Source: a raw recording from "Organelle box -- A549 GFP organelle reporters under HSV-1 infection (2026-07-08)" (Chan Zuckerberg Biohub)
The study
Live human lung adenocarcinoma cells (A549), each well carrying one GFP-tagged organelle marker, are left uninfected or infected with mCherry-tagged herpes simplex virus 1 (HSV-1) at MOI 3 and imaged on a spinning-disk confocal. For this marker there are 18 uninfected fields (wells A3, D3) and 32 infected fields (wells B3, C3).

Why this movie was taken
It is one uninfected control field from that collection, a comparison for infected wells; it was not chosen for what it shows and may be uneventful. Top left: GFP-TOMM70, mitochondrial outer membrane, a maximum projection that may not span the whole cell depth. Top right: label-free phase, one plane. Bottom left: the virus's mCherry channel, one plane; no virus was added here. Bottom right: Hoechst (DNA), one plane. Seven frames, at 0, 3, 6, 9, 12, 15 and 18 h after virus was added to the infected wells; 0.351 µm per pixel. Cells can move, divide or detach unseen between frames. Fluorescence is reduced in size, shown with gamma 0.7 and fixed contrast, and the brightest parts can saturate. Bleaching, drift and focus are not corrected. Fields of one well may overlap and are not independent replicates.

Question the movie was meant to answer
Without virus, what happens, if anything, to the mitochondrial marker, nuclei and cell layer over 18 h?

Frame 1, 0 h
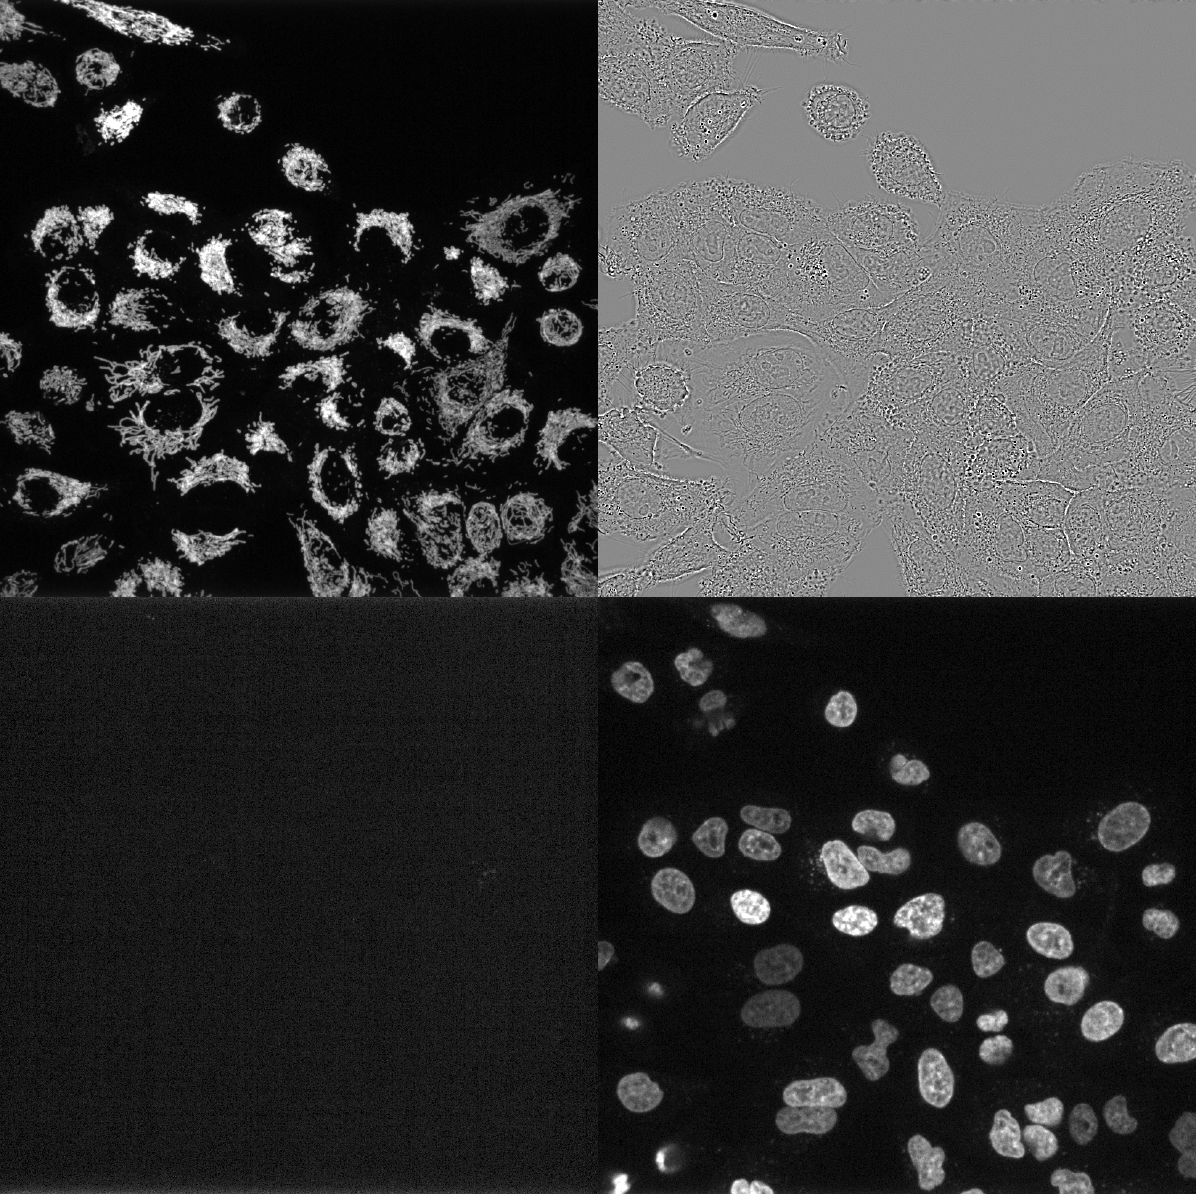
These A549 cells form a patchy epithelial sheet, and GFP-TOMM70 marks the outer membrane of their mitochondria, where TOMM70 normally acts as a receptor for incoming precursor proteins. In other work, mitochondria in such cells continually fuse, divide and travel along microtubules, so network shape reflects the balance of these processes as well as cell shape. HSV-1 is known to reorganise mitochondria, for example fragmenting them and drawing them toward the nucleus in keratinocytes (PMC6132932), and to alter nuclei; this virus-free well asks how much changes over 18 h through growth, migration, division and death alone.

At the start most cells are spread and joined into a sheet that borders open substrate, with two compact cells in the gap. Mitochondria gather around the nucleus, often as a cap on one side, and thin out toward the periphery. Their form already varies: two neighbouring flat cells carry long, branched tubules, while many others hold short or densely packed elements. The flat pair also share large, dim Hoechst-stained nuclei, so they are possibly sisters. Most nuclei are intact interphase ovals, though some are lobed. Two small, bright, blurred DNA bodies at the left each sit in a compact cell packed with mitochondria, so they are probably sisters finishing mitosis rather than dying cells; one cell near the upper left has a small nucleus beside irregular DNA pieces but a full set of mitochondria. No cell shows clear mCherry signal, as expected without virus. Thus fragmented-looking mitochondria and odd nuclei exist here without infection.

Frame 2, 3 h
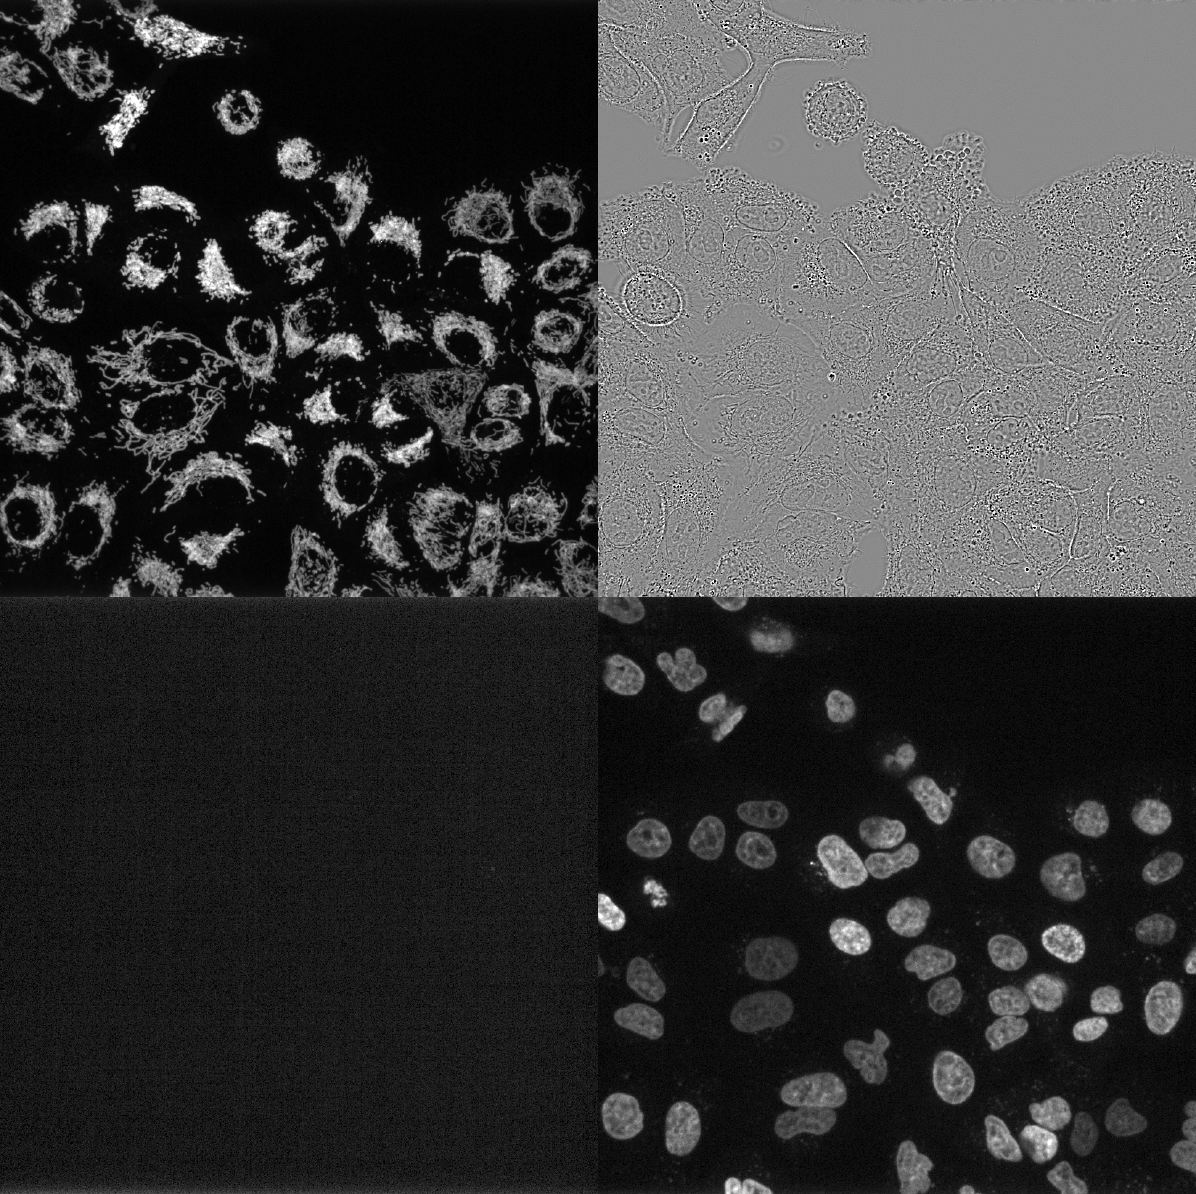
The sheet is proliferating and spreading. Near its open edge, one large nucleus has been replaced by two smaller, matched nuclei, each with its own ring of tubular mitochondria. A second large nucleus and its mitochondrial ring, deeper in the sheet, have likewise given way to two smaller sets. Both were probably divisions completed between frames. A third cell, at the left, has rounded up around clumped DNA, and its mitochondria are now short and ring the cell. It is probably in early mitosis, when Drp1 is known to promote mitochondrial fission (PMC8595210); apoptosis is less likely but not excluded.

The two compact, bright DNA bodies at the left are now replaced by paired intact nuclei in respread cells, which supports late mitosis over death.

A cell has also pushed into the gap and touches a compact one. Its blebbed front faces open substrate while a fan of long, thin strands, probably retraction fibres, trails back into the sheet, so it seems to have crawled forward from behind the edge. Its mitochondria are drawn out along the same axis. The flat pair keep their long tubules, so network shape can persist for hours. No mCherry signal appears.

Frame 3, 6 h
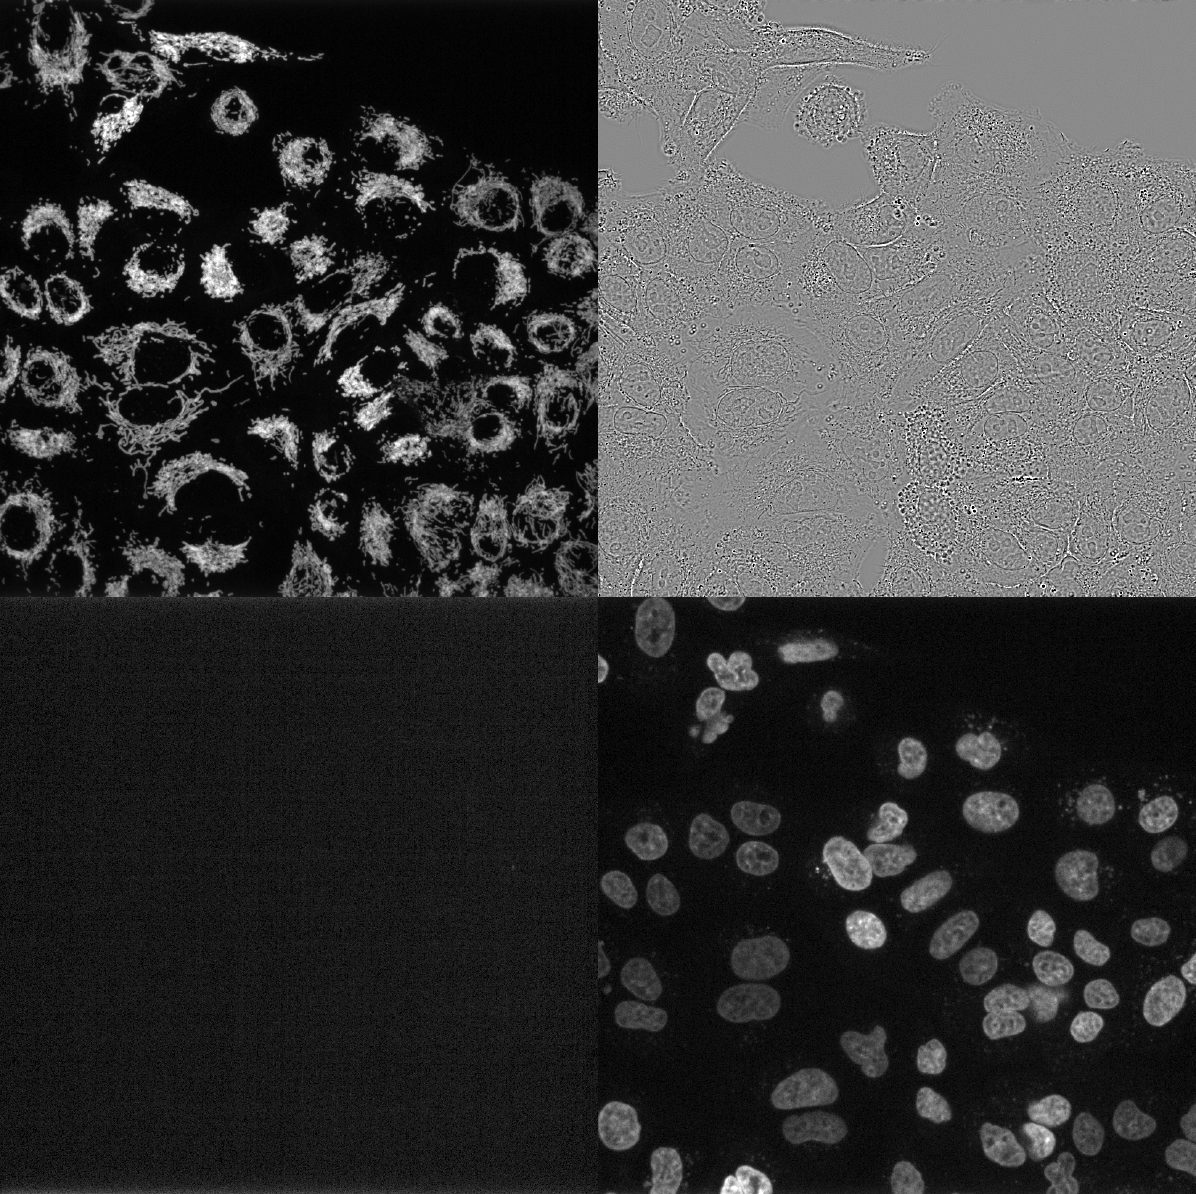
The sheet keeps dividing and closing its gap. The rounded cell at the left has become two flat neighbours with matched, intact nuclei, confirming mitosis and ruling out apoptosis. Each daughter has its own ring of mitochondria, so the organelles were shared between them. Two more large nuclei deeper in the sheet, each encircled by mitochondria at 3 h, now appear as smaller pairs with separate mitochondrial sets. Both probably divided between frames; one pair is still thick and granular in phase, so it may not have finished respreading.

At the edge, the cell that had entered the gap has spread a broad, thin margin. The compact cell it touched has flattened, and its irregular DNA now appears as one intact nucleus, which argues against death. Another edge cell has elongated, carrying mitochondria into its protrusion, probably along microtubules. The other compact cell stays round.

The flat pair rearrange but keep their long tubules, so dividing and migrating neighbours do not impose a field-wide change in network form. No mCherry signal appears.

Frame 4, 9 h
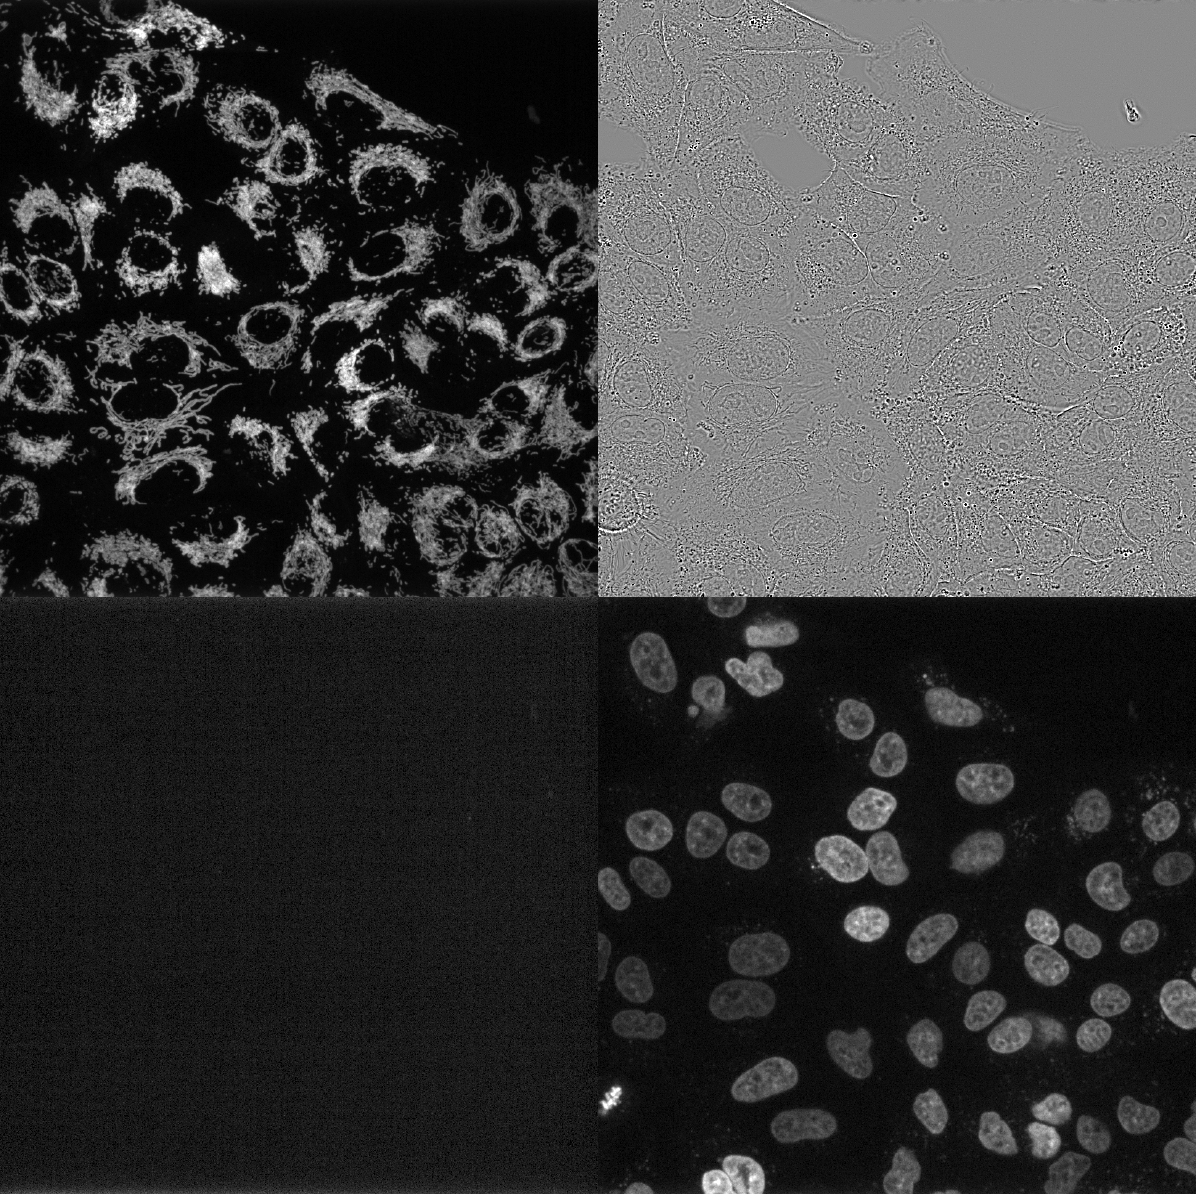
The sheet has almost sealed its gap, and another cell has entered mitosis. The last round, isolated cell has spread, enlarging its nucleus outline and mitochondrial ring, and now lies against a neighbour. Only a small bare patch remains between them and the left part of the sheet. Toward the outer border, an edge cell has advanced with a broad lamella and drawn mitochondria out along its margin, probably on microtubules. The elongated cell has instead pulled back, so edge protrusion is reversible.

At the left, a large interphase nucleus has become a compact bar of condensed chromosomes inside a rounded cell, consistent with prometaphase or metaphase. Its mitochondria form a tighter ring around the chromosomes. The thick, granular pair has flattened and its nuclei have moved apart, supporting respreading after division.

The flat pair still holds long tubules beside cells with short, dense mitochondria. Network form therefore stays cell-specific as the sheet closes, and no infection signal appears.

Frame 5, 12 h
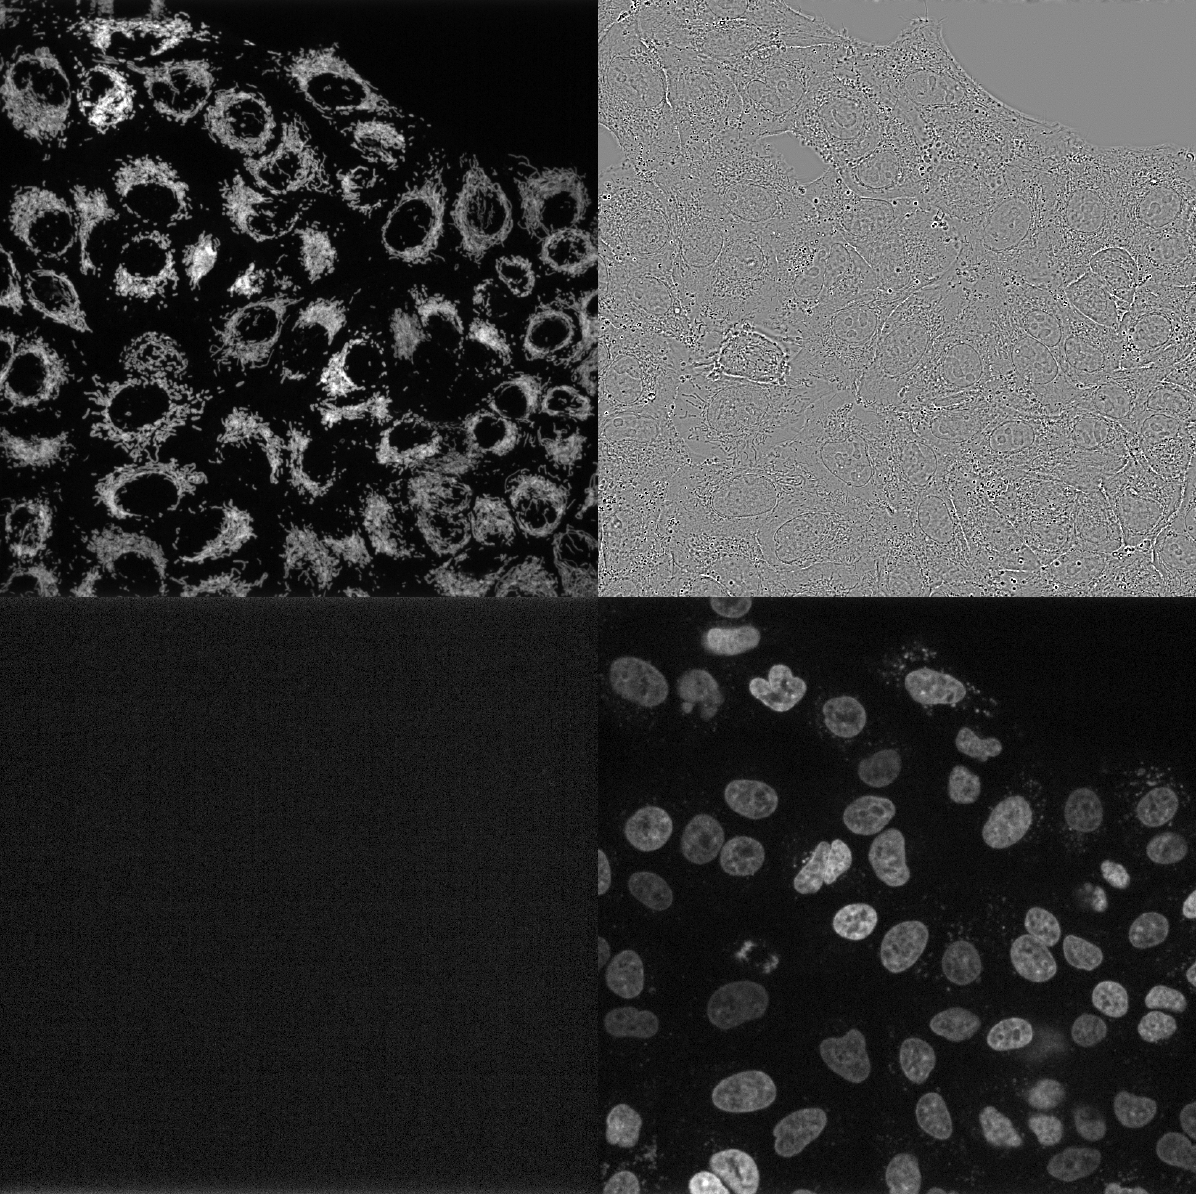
The flat pair has lost its long tubules as one of its cells divides. The upper cell has rounded up around two parallel bars of condensed chromosomes about 11 µm apart, which places it in anaphase, and its mitochondria are short pieces spread through the cell body. This matches other work, in which Drp1-driven fission keeps mitochondria fragmented until chromosomes have separated (PMC8595210). Its neighbour also has shorter, rod-like mitochondria but keeps an intact, flat interphase nucleus. It may be a sister nearing mitosis, but stress or changed cell contacts could also shorten the network. The tubular form I called persistent was therefore a state these cells can leave within 3 h, without virus.

Proliferation continues elsewhere. Four single nuclei, one near the outer edge, two at the right and one mid-sheet, are replaced by smaller pairs, probably new daughters. The left-border metaphase cell now seems to be represented by an intact nucleus, suggesting mitotic exit; a second daughter cannot be assigned. The internal gap has shrunk to a small slit, while part of the outer edge has pulled back slightly. No mCherry signal appears.

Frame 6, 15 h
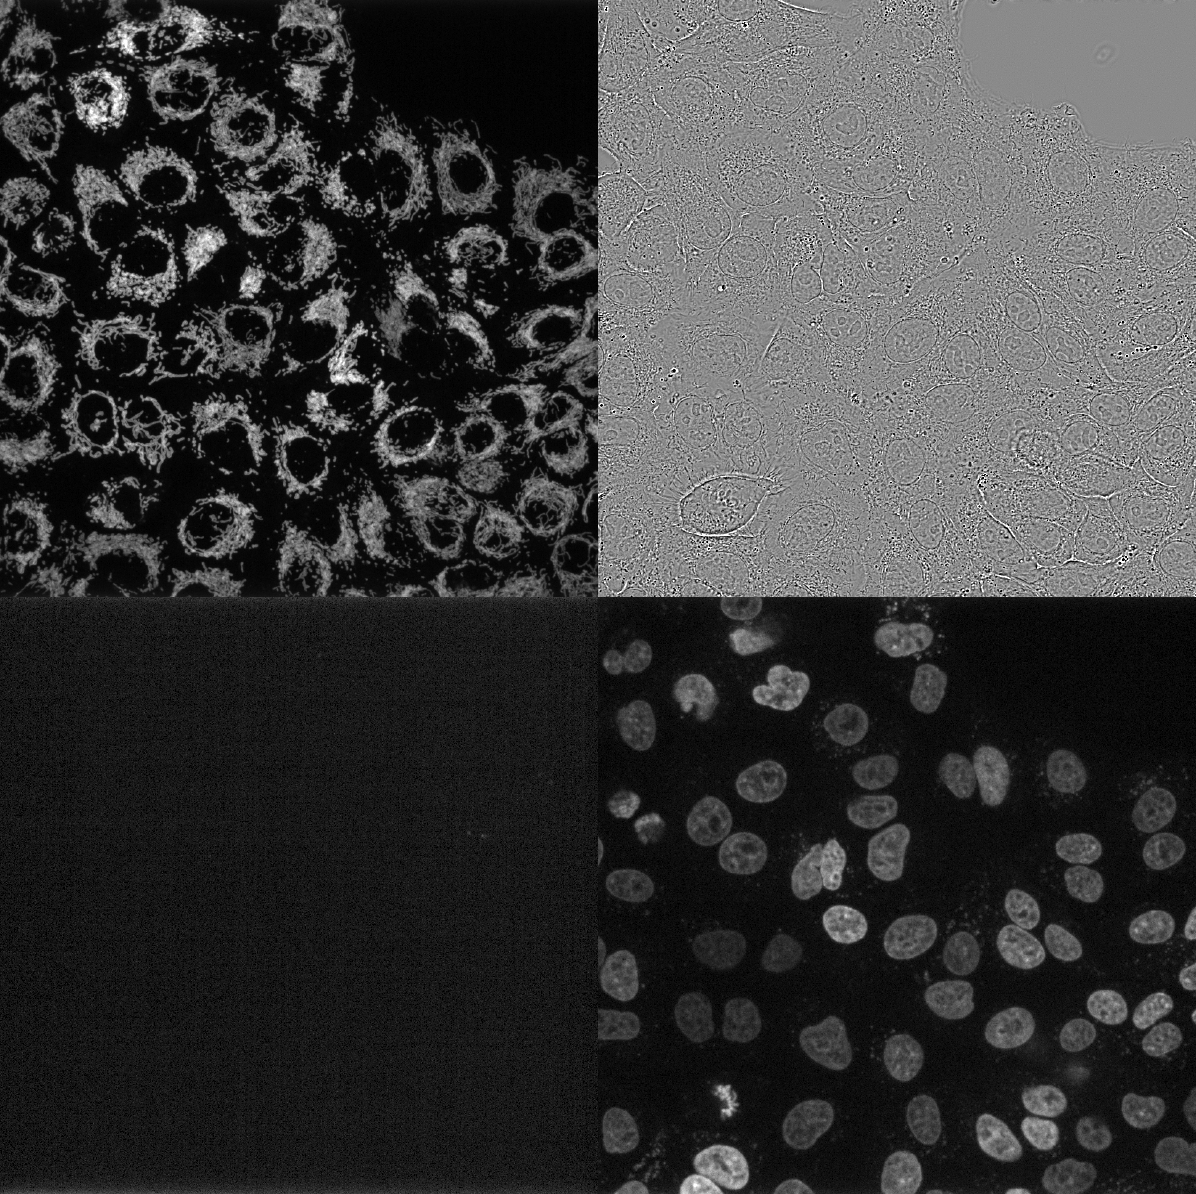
Both cells of the flat pair have now divided, and their descendants are already rebuilding tubular mitochondria. Where two cells lay, four small, dim, intact nuclei now sit in two matched pairs, each nucleus with its own mitochondria. The neighbour whose network had shortened at 12 h therefore was probably approaching mitosis, which weakens the stress explanation. Several daughters carry longer, curved or branched tubules again, so division-linked fragmentation reverses within one 3 h interval, probably as Drp1-driven fission falls and fusion regains ground.

Just below them, a cell with a large oval nucleus has rounded up around a compact, ragged bar of chromosomes, consistent with metaphase, and its mitochondrial ring has broken into short pieces. At the left, a single nucleus has given way to two small, bright ones, probably fresh daughters.

The small interior gap is now closed, and the outer edge has advanced, covering roughly 800 µm² of bare substrate with no clear retraction. Lobed nuclei persist, so they need not signal death. No cell shows clear mCherry signal.

